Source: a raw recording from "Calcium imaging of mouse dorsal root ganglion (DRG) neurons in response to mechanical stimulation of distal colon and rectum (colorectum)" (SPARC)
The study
The authors record dorsal root ganglia (DRG, T12 to S1) still connected to the mouse colorectum ex vivo, in 32–34°C Krebs solution, to characterise how colorectal sensory neurons respond to mechanical and chemical stimuli and in which ganglia they lie.

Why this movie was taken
It is one of many routine recordings of mechanical stimulation. It shows the L2 ganglion of a female, 20.1 weeks, zymosan group (not explained in the record). VGLUT2 sensory neurons express GCaMP6f, brighter when calcium rises. The file name suggests graded colorectal distension (15 to 60 mmHg); onset times are not recorded. Top: widefield fluorescence, reduced in size. Bottom: the same field, aligned, each spot's rise over baseline relative to its surroundings (black none, white 4%), lightly smoothed. It hides whole-field changes; movement, focus shifts or debris can light it up, and rings or crescents are probably dust. 175 frames, about 35 s (timed from this mouse's other recordings); one frame in 12 kept, so brief events may be missed. Scale not recorded. Only a small share of the neurons serve the colon.

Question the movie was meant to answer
Do any neurons in this ganglion change calcium during the recording, and if so which, when and for how long?

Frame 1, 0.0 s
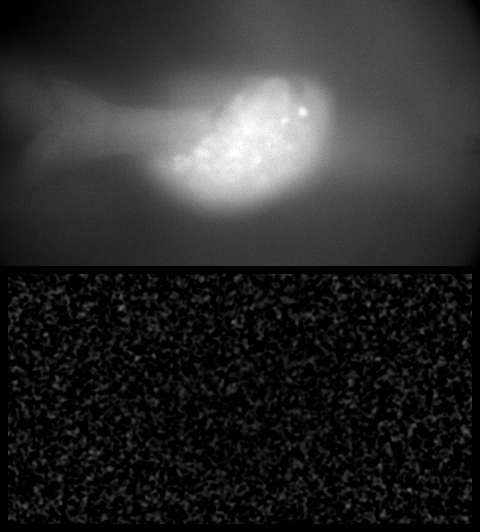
The L2 dorsal root ganglion holds the cell bodies of sensory neurons whose single axon splits, one branch reaching peripheral tissue and the other the spinal cord. It glows as a compact oval mass, with a dimmer nerve or root leaving one end and forking further out; which branch this is cannot be told here. VGLUT2 neurons, the glutamatergic majority of sensory neurons, carry GCaMP6f. When distension stretches the colorectal wall, mechanosensitive endings depolarise and fire. Spikes that travel back to the soma open voltage-gated calcium channels, so the cell body brightens within a fraction of a second and then fades over seconds as calcium is cleared. The experiment probably asks which somata respond to graded pressure, and because few neurons here serve the colon, only scattered cells should light up.

At this moment the ganglion appears to be at rest. Several round somata stand out, the brightest near the end away from the forked nerve, but steady brightness can reflect high GCaMP expression, resting calcium or a superficial position, so it is not evidence of firing. The relative-rise map shows only fine grain, no stronger over the ganglion than outside it, so no neuron shows a detectable calcium rise yet.

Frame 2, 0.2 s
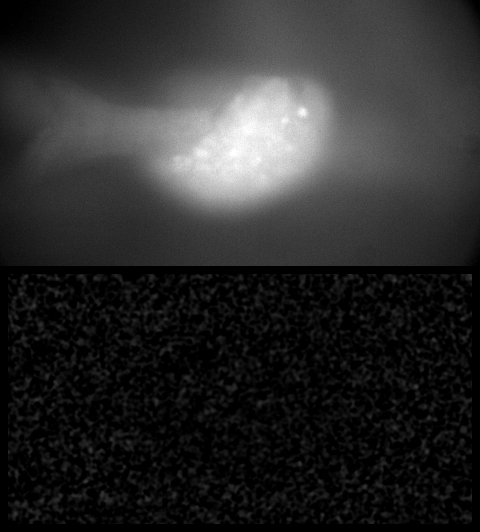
The L2 neurons remain at rest over this fifth of a second. No cell body shows a calcium rise: the relative-rise map still carries only fine grain, slightly weaker than before and no stronger over the ganglion than over the surrounding field. The bright soma far from the forked nerve and the cluster near the nerve's exit remain visible in the raw image. The cluster looks slightly crisper, but without a matching signal in the map this is more likely a small focus or position shift than calcium entry.

GCaMP6f can report a burst of spikes within such an interval, so a strong burst in a well-focused neuron would probably have begun to show. Sparse firing, or activity in deep, blurred cells, could still be missed. Because the distension onset is unknown, this quiet cannot tell an unstimulated colon from afferents that do not respond.

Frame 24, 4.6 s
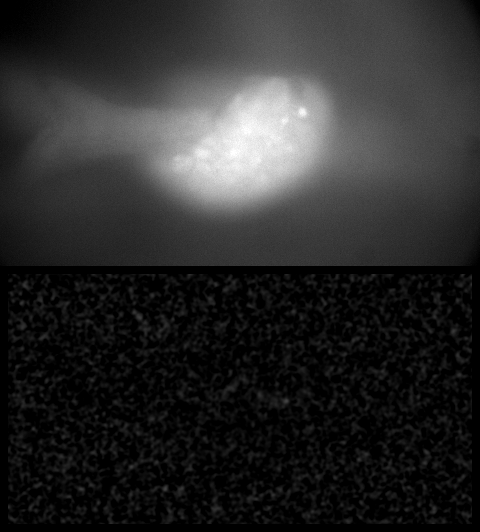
One L2 neuron probably has a weak calcium rise, while nearly all the others stay at rest. From about 1.8 s a compact, soma-sized spot appears in the relative-rise map, in the part of the ganglion away from the forked nerve and about two soma widths from the smaller bright soma. It reaches nearly 1% by 2.2 s, holds until about 3.4 s and has lost roughly a third of that by 4.6 s. The raw image shows no obvious brightening by eye, although the site rises against its surroundings there too, by about 1.5% at its peak.

A rise over about half a second, a short plateau and a slower fade would fit a few spikes opening calcium channels in one soma, followed by calcium clearance. A second, fainter spot lies less than two soma widths away, toward the nerve. It flickers near 1.2 s and is about as strong as the first at 3.6–4.2 s, so a neighbouring neuron may also be weakly active. The tissue hardly moves over this interval. With no known pressure onset, neither site can be called a distension response; spontaneous firing is equally possible.

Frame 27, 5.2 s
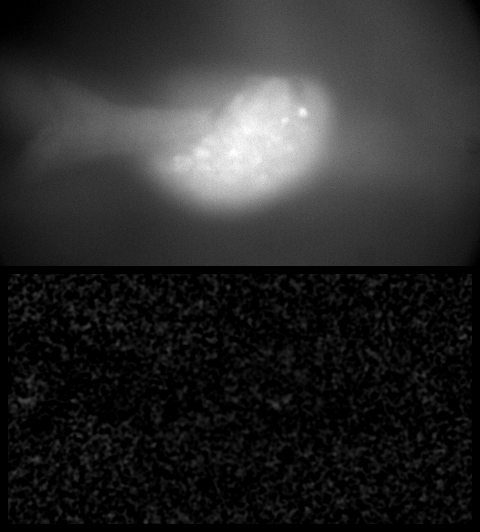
The first L2 neuron is slowly losing its calcium while its faint neighbour holds level or begins to gain, so by 5.2 s the two spots are about equally weak. This exchange between two fixed sites explains why the combined patch seems to change outline from frame to frame: neither spot moves, but their relative brightness shifts. Calcium clearance in one soma and sparse firing in the next would produce it. No other cell body shows a convincing rise.

Meanwhile the whole field dims from 4.6 s and is darkest near 5.0 s, by about 2% over the ganglion and nearly 4% over the bath beside it. A loss shared by tissue and bath, and proportionally greater outside the cells, cannot be neuronal calcium; a flicker of the lamp or something crossing the light path is likelier. A crescent-like patch at the far end of the forked nerve appears with this dimming, where no sensory cell bodies are expected, so it probably has the same origin. Whether the colon is being distended yet remains unknown.

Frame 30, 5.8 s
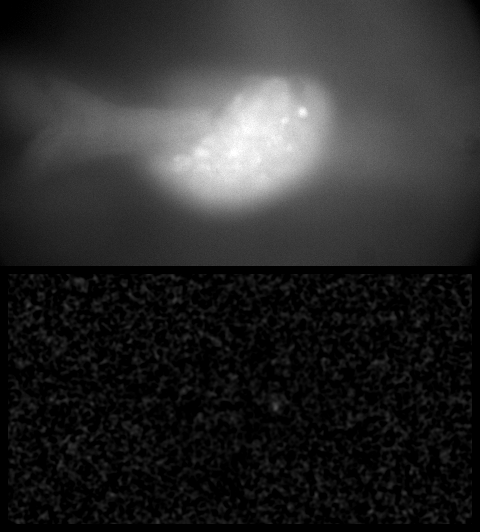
The neighbouring L2 neuron, the one nearer the nerve, now probably takes over. Its spot grows from 5.2 s into a compact, roughly round signal of about 0.8% by 5.8 s, while the first neuron, closer to the smaller bright soma, sinks to about 0.3%. The activity has therefore passed to a second soma rather than returned in the first. Calcium entering faster than pumps and buffers remove it, as a few more spikes arrive, would give this half-second climb. The rise is not obvious in the raw image by eye, so firing is probably sparse or the cell lies deep.

The field regains its normal brightness over the same half second, but that recovery is shared by tissue and bath and could not single out one soma. A focus change or tissue shift should also affect the brightest somata, yet they give no comparable signal. The patch at the far end of the forked nerve has faded. Two neighbours active in turn cannot show whether the colon is being distended or each is firing spontaneously.

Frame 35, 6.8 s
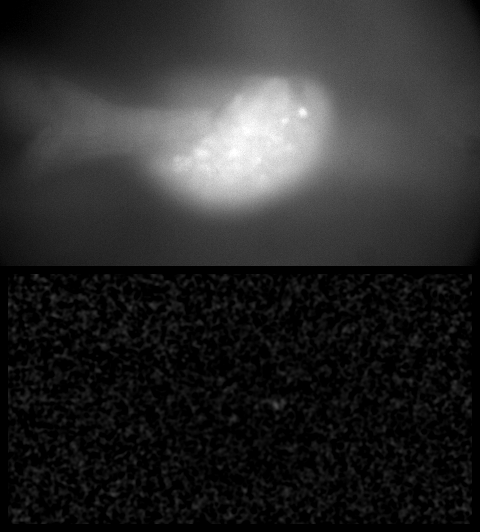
The second L2 neuron probably goes on gaining calcium until about 6.2–6.4 s, when its rise reaches about 1.2%, and then begins to lose it, down to about 0.8% at 6.8 s. The whole climb from 5.0 s takes a little over a second. That suits several spikes arriving in succession better than one brief burst, which should peak almost at once and then decay.

By 6.8 s the spot is dimmer and seems extended toward the smaller bright soma. That extension lies at the first neuron's site, which keeps a faint signal of about 0.3–0.45% throughout, so a weakly active neighbour explains it better than spreading calcium or moving tissue. No other soma shows a lasting rise, so activity is limited to this adjacent pair and the ganglion gives no sign of wider recruitment.

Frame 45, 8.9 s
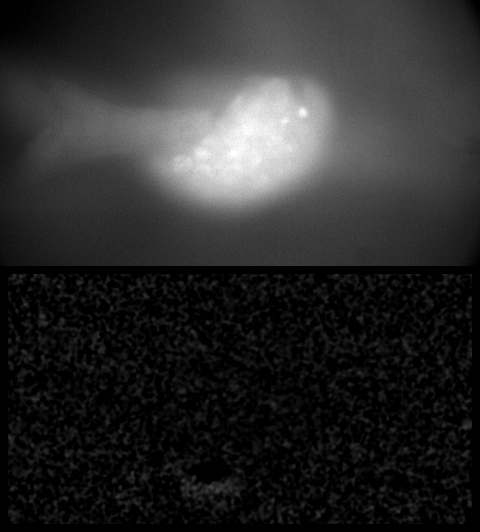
Two adjacent L2 neurons are briefly active together and then both fall quiet. The second neuron recovers to nearly 1% at 7.2 s and then declines. The first, closer to the smaller bright soma, rises again at 7.6–8.2 s to about 0.65%, so for about half a second the two spots stand side by side. What looks like one patch breaking up is this pair. The first is back in the grain by 8.6 s and the second is only a trace by 8.9 s. Calcium clearance after a few spikes could give fades of this length. Near-simultaneous activity could reflect a shared drive, or coincidence in two cells firing irregularly.

At 8.9 s the ganglion margin, on the side facing away from the bright somata, dims over an oval area, with a faint band just outside it. This is unlikely to be neuronal: the oval is far larger than a soma, and the band lies beyond the cell bodies. Debris drifting in the bath or movement of the margin is more likely.

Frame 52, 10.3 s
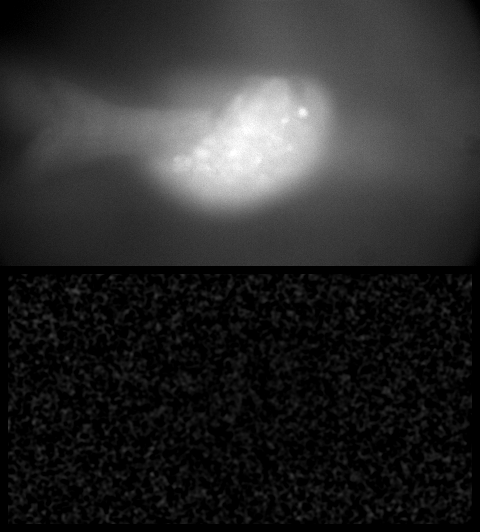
The L2 neurons come to rest. The second candidate finishes losing its calcium by about 9.5 s, its neighbour is already at baseline, and neither rises again through 10.3 s. If their earlier signals were firing, it has stopped or become too sparse for GCaMP6f to report at this depth. In other work, colonic afferent endings fire repeatedly while stretch is maintained (PMC3791392). The return to baseline therefore gives no sign of such sustained drive here, though without pressure timing it cannot exclude a distension that has ended or not yet begun.

The dim oval at the ganglion margin is nearly gone by 9.1 s and absent by 9.3 s, while the faint band gives way briefly to a patch farther from the ganglion. This supports drifting debris over a neuronal cause. A faint speck just beyond the nerve end of the ganglion at 9.3 s does not last.

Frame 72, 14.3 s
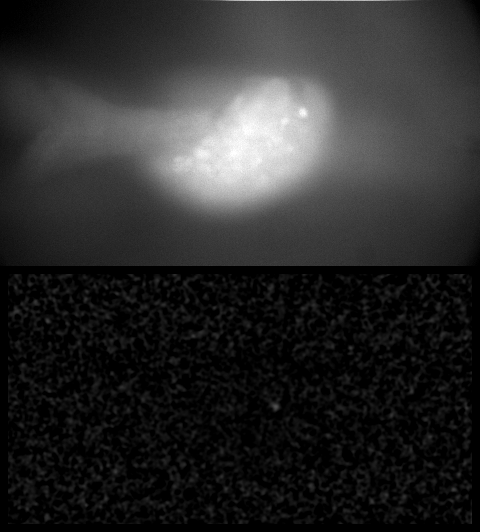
The second L2 neuron, the one nearer the nerve, probably begins a new calcium rise, while its neighbour and the other cells stay quiet. Its spot emerges from the grain at about 10.9–11.1 s, at the same place as at 5.8–8.4 s, is slightly drawn out to one side at first, and becomes compact by about 12 s. It then holds a plateau of 0.8–1% through 14.3 s.

A climb over about a second followed by more than two seconds at a steady level would fit renewed firing, with calcium entry repeated often enough to offset clearance. Recurrence at exactly one place makes random grain or drifting debris unlikely. The field also begins to drift slightly from about 11.5 s, but the rise started earlier and levelled off while the drift continued. A shift of that size would change this site's brightness far less than is seen. The rise is not obvious by eye in the raw image. Without pressure timing, spontaneous bouts and distension-driven firing cannot be separated.

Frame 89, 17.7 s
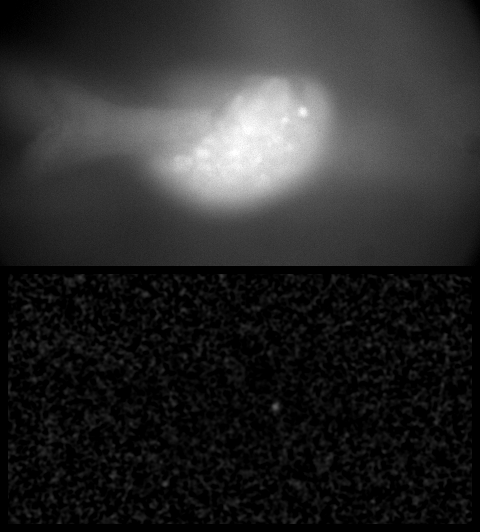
The second L2 neuron probably keeps firing, in two surges separated by a lull, which extends this bout to nearly seven seconds. Its calcium falls to about half by 15.3–15.5 s, climbs again to the highest level so far, about 1.2%, at 16.9 s, and has eased to about 1% by 17.7 s. In this preparation somatic GCaMP6f returns to baseline within one to two seconds after a spike (PMC6513768), so a signal this long probably needs repeated calcium entry. The dip is well outside the noise, so it probably marks slower firing rather than a signal lost in grain.

The spot stays compact, without the earlier side extension. The field jumps abruptly at about 17.3 s, and the spot neither vanishes nor moves, which favours one active soma over shifting tissue. No neighbour joins it. Prolonged activity would suit an afferent held under stretch, but equally an ongoing spontaneous discharge, since pressure timing is unknown.

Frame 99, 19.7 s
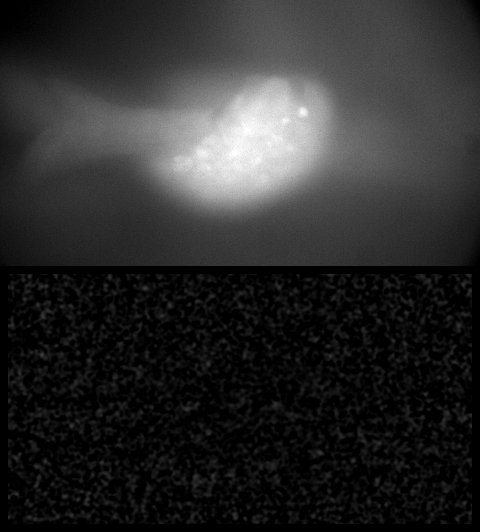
The second L2 neuron has probably stopped firing, or nearly so, and its calcium falls back toward baseline after a bout of nearly nine seconds. Its spot holds about 1% through 18.1 s, drops to about 0.65% by 18.7 s and 0.5% by 19.3 s, and at 19.7 s is a diffuse smudge that has not yet quite reached baseline.

Until it is nearly lost, the spot dims in place without spreading to either side. That is what pumps and buffers clearing calcium from one soma should produce. Losing half the signal takes about a second, slower than the recovery expected after a single spike, so a few further spikes during the decline are possible.

No neighbour brightens as this cell falls silent. An afferent released from stretch would quieten this way, but so would a spontaneous bout that ends by itself.

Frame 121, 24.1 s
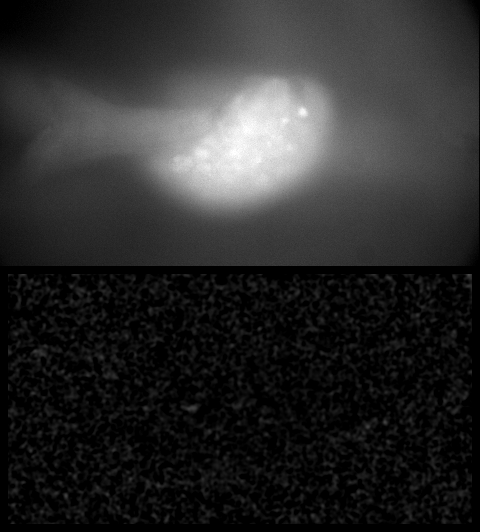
The second L2 neuron completes its return to baseline by about 21.3 s, without a detectable restart, so its calcium took about three seconds to clear from the last plateau. No other soma shows a convincing rise.

A different site brightens at the ganglion's edge where the nerve joins it, beside the soma cluster. It steps up at 19.7–19.9 s, just as the field jumps, and again near 22 s, staying below 1%. It is flat and curved, unlike a round cell body. A second curved patch within the ganglion and a faint patch at the far end of the forked nerve appear at the same moment, although those places share no soma. A small displacement against dust or a bright edge therefore explains it better than a neuron being recruited. The second neuron's spot behaves in the opposite way, fading as these patches come on, so displacement of this kind does not account for its earlier rises.

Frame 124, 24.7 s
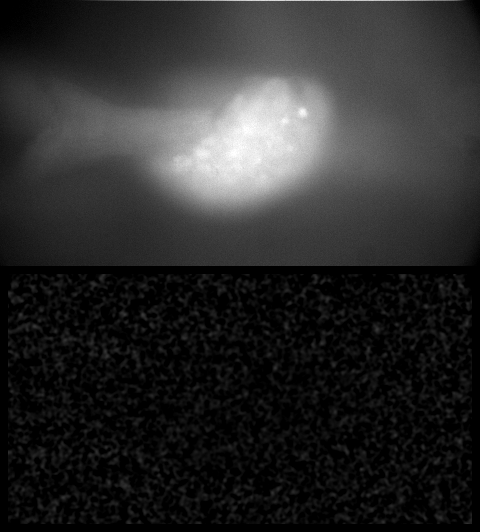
The L2 ganglion shows no active neuron in this interval, and the patch at its edge, where the nerve joins it, was probably never one. It is clearly weaker by 24.3 s and lost in the grain by 24.5–24.7 s, falling within about 0.4 s after more than four seconds. That is the reverse of a typical calcium transient, in which entry during spikes is quick and clearance slower. The curved patch within the ganglion and the one at the far end of the nerve weaken over the same frames. A thin blank strip returns at the top edge of the raw image at 24.5 s, so the field has jumped, which is the shared cause.

Neither of the adjacent neurons that were active earlier shows a convincing rise. What moved the tissue is unknown; tugging by the attached gut is possible, but this cannot be read as a sign of distension.

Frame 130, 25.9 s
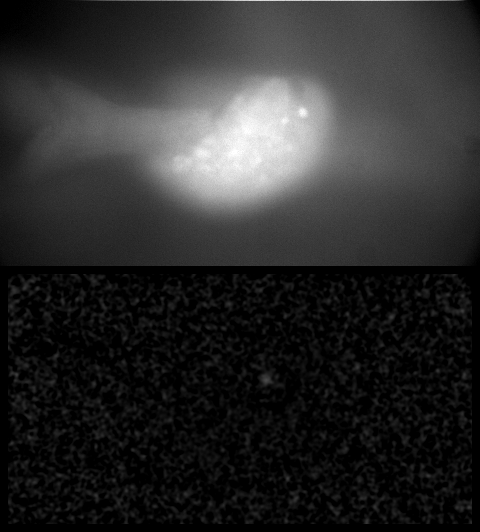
A third L2 neuron probably begins a calcium rise, in the upper ganglion beside the smaller bright soma and on the side away from the brightest one. Its site is just above the grain at 25.1–25.3 s and grows in place into a compact, roughly round spot of about 0.9% at 25.9 s. A build-up over about half a second to a second fits spikes opening calcium channels in one soma, and differs from the flat patches that appeared and vanished when the field jumped.

This is a different cell from the two active earlier: it lies three or more soma widths from both, and neither of them is lit now. The last field jump came before the rise began, and the tissue is nearly steady while it builds, so movement is an unlikely cause. By eye the raw image shows no clear brightening, and the rise is still well below 4%. No other neuron joins it, and a link to distension remains untestable.

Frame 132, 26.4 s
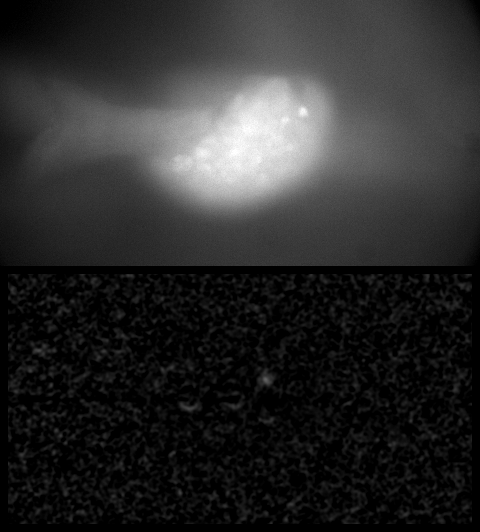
One L2 neuron in the upper ganglion probably goes on gaining calcium. The rise that began at about 25.3 s holds its place, stays compact and is a little stronger by 26.4 s, so it has now grown for about a second. Continued sparse spiking would do this if calcium enters faster than it is cleared. The rise is still far below 4%, with no clear brightening in the raw image.

The other new signals are unlikely to be neurons being recruited. Thin crescents appear from 26.1 s near the nerve exit and by 26.4 s at two places within the ganglion, all curved the same way. Separate somata filling with calcium should give round spots, so a shared shift against dust fits better, and the blank strip at the top edge has also gone. The neuron's spot came before the crescents and lacks their shape, which favours firing, although movement may add to its latest strengthening. No other soma joins it.

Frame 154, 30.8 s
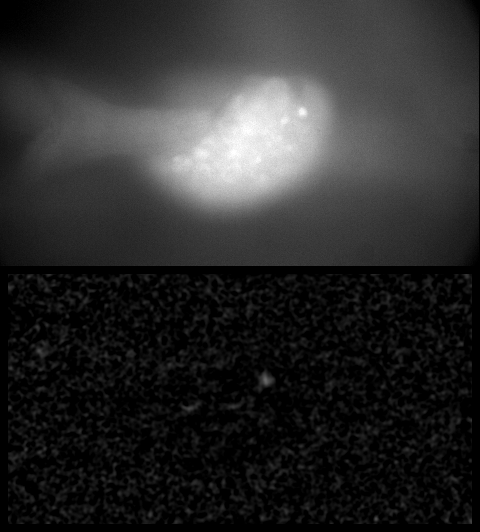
The upper L2 neuron probably holds its calcium raised for the whole interval, so this rise has now lasted about five and a half seconds. Its spot stays in one place and climbs to about 1.4% by 27.6–27.8 s, dips to about 1% at 28.6 s, recovers by 29.2 s and then stays near 1.2–1.3% through 30.8 s. In this preparation somatic GCaMP6f returns to baseline within one to two seconds after a spike (PMC6513768). A plateau therefore needs repeated calcium entry roughly matching clearance, and the slow waves on it could be changes in firing rate.

The two main crescents also persist, one near the nerve exit and one within the ganglion. They keep their shape, as a lasting displacement against dust would, not filling somata. A shift of the size seen here would brighten the neuron's site by only a small fraction of its rise, though it could add to the waves, since the crescents also strengthen near 29 s.

No other soma joins. An afferent under maintained stretch could fire this steadily, but so could a spontaneously active cell.

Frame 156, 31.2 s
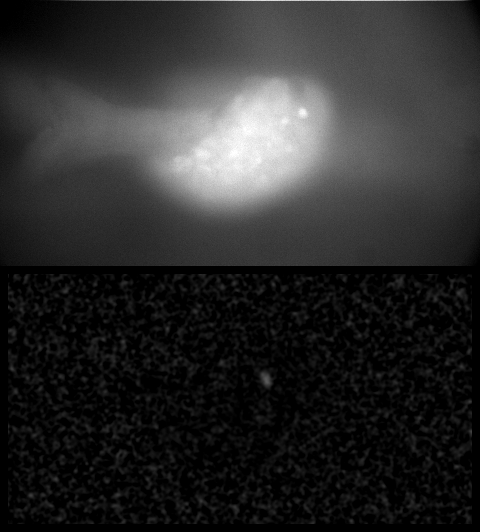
The upper L2 neuron probably still holds its calcium raised, and the case for real firing is now stronger. The crescents near the nerve exit and within the ganglion are barely visible at 31.0 s and lost in the grain by 31.2 s, and the blank strip has returned at the top edge of the raw image, so the field has moved again. The neuron's spot stays in place at nearly the same strength. It does not depend on the displacement that lit the crescents.

The spot does lose its side extension and becomes a narrower oval, so displacement probably added a little at its edges. The remaining core, still well below 4%, fits one soma whose repeated spikes keep renewing calcium entry, now for about six seconds. No neighbour joins it, and without pressure timing the drive could be colonic stretch or spontaneous discharge.

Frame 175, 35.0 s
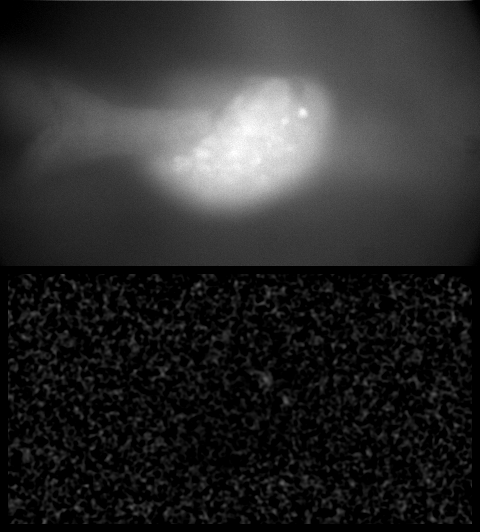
The upper L2 neuron probably keeps firing to the end of the recording, a rise of about ten seconds. Its spot stays compact and in place at about 1.1–1.35% through 34.6 s. By 35.0 s it is a little dimmer, near 0.95%, and drawn out to one side, but the grain is also stronger in this last frame, so a real decline cannot be told from noise.

A second small spot emerges from about 34.0 s and strengthens steadily to nearly 0.9% at 35.0 s. It lies about two soma widths from the smaller bright soma, at the place of the first neuron, the one active around 2–5 s and again near 8 s. It is not at the site of the neighbour that was active at about 5–9 s and 11–20 s, which stays dark. The first neuron is therefore probably starting a third rise as the recording stops. The site also rises against its surroundings in the raw image, so the signal is not just grain.

Three weakly active neurons therefore emerge, two adjacent and one apart, all well below 4%. Without pressure timing, none can be called distension-responsive.

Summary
The L2 ganglion houses somata of VGLUT2 sensory neurons, some probably serving the colorectum. When spikes invade a soma, calcium enters and GCaMP6f brightens; pumps and buffers then dim it.

Most neurons stayed quiet for 35 s. Three soma-sized sites brightened weakly. The first, about two soma widths from the smaller bright soma, rose at about 1.8–5.4 s, 7.6–8.2 s and again from 34 s to the end. Its neighbour, less than two soma widths away, was faintly active around 4 s, then rose at about 5–8.7 s and 11–20 s. The third, in the upper ganglion, rose at 25.1 s and held until the recording stopped. Repeated spikes could sustain these signals. A whole-field dimming near 5 s, an oval at the margin near 9 s and crescents at 19.7–24.3 s and 26.1–30.9 s were probably not neuronal; the crescents came and went with jumps of the field.

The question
Yes, probably three neurons, each rising about 1–1.5% in the map and up to about 2.5% against nearby tissue in the raw image, not obvious by eye. The longest rises lasted about 3.5 s in the first, nine in the second and at least ten in the third. Movement is an unlikely cause: shifts as large as those seen would change these sites by about 0.3% at most, and the spots did not follow the field's jumps. The first site also rose at about 4–8 s in another distension recording of this ganglion, which supports a real, recurrently active cell; the other two did not. A soma near the opposite margin that rose strongly in that recording and in one of mucosal flow stayed quiet here. Firing is still inferred: the rises are slow and smaller than the more than 3% reported per spike in this type of preparation (PMC6513768), perhaps because the cells are out of focus. Without pressure timing, no distension response can be assigned.

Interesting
1. The first two neurons lie side by side, were active partly in turn, and overlapped near 8 s. They could share a drive from the gut, fire independently, or influence each other within the ganglion. Confidence that they are two cells is high; that they are linked, low. Record gut pressure alongside calcium, repeat without distension, and block the nerve to the gut.

2. The third neuron held a plateau instead of a brief transient. This could be a slowly adapting afferent or ongoing discharge, which may follow inflammation. In an earlier study with this method each pressure step lasted 5 s (PMC6513768), shorter than this rise, but steps may follow one another without a pause. Confidence in a real rise is fairly high, in its cause low. Apply timed single steps with a simultaneous calcium-insensitive fluorophore, and compare with uninflamed mice.

3. None of the three sites coincides with the brightest somata. Active cells may be dim or deep, with surrounding glow diluting their rise, so steady brightness may be a poor guide to which neurons fire. I am fairly sure of the mismatch, but not of its cause. Two-photon imaging at several depths, with retrograde labelling from the colon, would show how large the true rises are and whether these somata serve the gut.

